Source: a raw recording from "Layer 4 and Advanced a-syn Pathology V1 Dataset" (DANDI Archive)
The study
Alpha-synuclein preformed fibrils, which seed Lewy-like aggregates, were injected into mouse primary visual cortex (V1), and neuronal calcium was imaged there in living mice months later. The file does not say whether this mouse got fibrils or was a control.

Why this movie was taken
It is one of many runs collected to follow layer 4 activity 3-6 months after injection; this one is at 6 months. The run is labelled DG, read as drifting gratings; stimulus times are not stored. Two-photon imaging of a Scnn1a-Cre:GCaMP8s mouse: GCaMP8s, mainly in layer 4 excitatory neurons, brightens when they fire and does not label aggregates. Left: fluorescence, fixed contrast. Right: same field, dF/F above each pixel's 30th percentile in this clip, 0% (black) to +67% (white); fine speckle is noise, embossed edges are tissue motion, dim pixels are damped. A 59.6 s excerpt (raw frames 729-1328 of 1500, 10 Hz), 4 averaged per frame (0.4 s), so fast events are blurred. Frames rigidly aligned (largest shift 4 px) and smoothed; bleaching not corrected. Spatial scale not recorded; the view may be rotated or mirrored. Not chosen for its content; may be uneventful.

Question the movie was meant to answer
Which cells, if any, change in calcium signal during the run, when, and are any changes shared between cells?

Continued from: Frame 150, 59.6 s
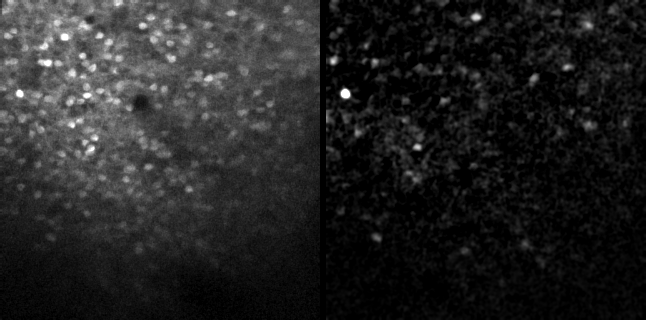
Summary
Layer 4 excitatory neurons receive thalamic and local cortical input. When they spike, calcium enters and GCaMP8s brightens; when firing slows, calcium is cleared and the signal fades. Over this minute, sparse subsets took turns while most neurons stayed near baseline. One neuron below the vessel-side pair held its calcium high from 6.8 to about 10.4 s, with a second rise at 8.8-9.2 s. Another reached the display limit at 15.2 s, and staggered recruitment followed at 16.8-19.2 s, including a neuron that stayed high to about 23 s and rose again at 26 s. Further groups rose around 25-27 s, 30 s, 34-35 s and 41.6-42.8 s; one neuron showed a process at both 30.4 and 34.8 s. Other neurons took over at 53.2-55.6 s, and an edge neuron was still saturated at 59.6 s. Beneath these turns, the diffuse neuropil signal rose and fell by several percent about every 4.0 s, with lows near 28.4, 32.8, 36.8, 40.4, 44.4, 49.2, 52.4 and 56.6 s. This points to a repeating visual drive shared by the field.

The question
The movie clearly shows that individual neurons change, and when: the vessel-side pair at 0-7 s, the neuron below it at 6.8-10.4 s, the cell at 15.2 s, the sustained cells at 16.8-24.4 s, the vessel-side neuron at 41.6-43.6 and 45.2-48.0 s, and the edge neuron at 57.2-59.6 s. Shared change is also present. The diffuse signal repeats every 4.0 s on both sides of the field, and somatic onsets are rare around its low: about 12% fall in the 30% of the cycle spanning it. Sideways tissue motion shows no such period. The same period appears in four other grating runs, in this and other mice, but not in one spontaneous run from another mouse. Individual cells join different cycles for different durations, so sharing is in timing more than in membership. Faint cells at 47.2 s and 52.8-56.8 s remain uncertain because of motion. Without stimulus times or treatment, the movie cannot show orientation tuning or any effect of alpha-synuclein.

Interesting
First, the 4 s rhythm probably follows the grating cycle. In layer 2/3 of mouse V1, neuropil responds to gratings more reliably than nearby somata do (PMC5519560), which would explain why the diffuse signal shows it best. I am confident of the period and fairly sure of a visual cause; slow depth movement could still add to single dips, such as 49.2 s. Aligning traces with stimulus, running and pupil records, with a calcium-independent reference channel, would settle it.

Second, close neighbours often take turns, as at 22.0-25.2, 43.6-47.2 and 53.2-55.2 s. They could have different stimulus preferences, since tuning in mouse V1 is largely intermixed with only weak clustering (PMC4974656), or compete through local inhibition. I am fairly sure of the separate time courses, but not of the mechanism. Repeated gratings would test tuning; silencing interneurons would test competition.

Third, a few neurons keep high calcium for seconds (6.8-10.4, 16.8-23.2, 58.0-59.6 s), longer than one 4 s cycle in one case. The first two dip and rise again, which favours repeated firing over slow clearance, but altered calcium handling could still contribute. Simultaneous electrical recording, then aggregate staining of the same cells in fibril-injected and control mice, would test this.

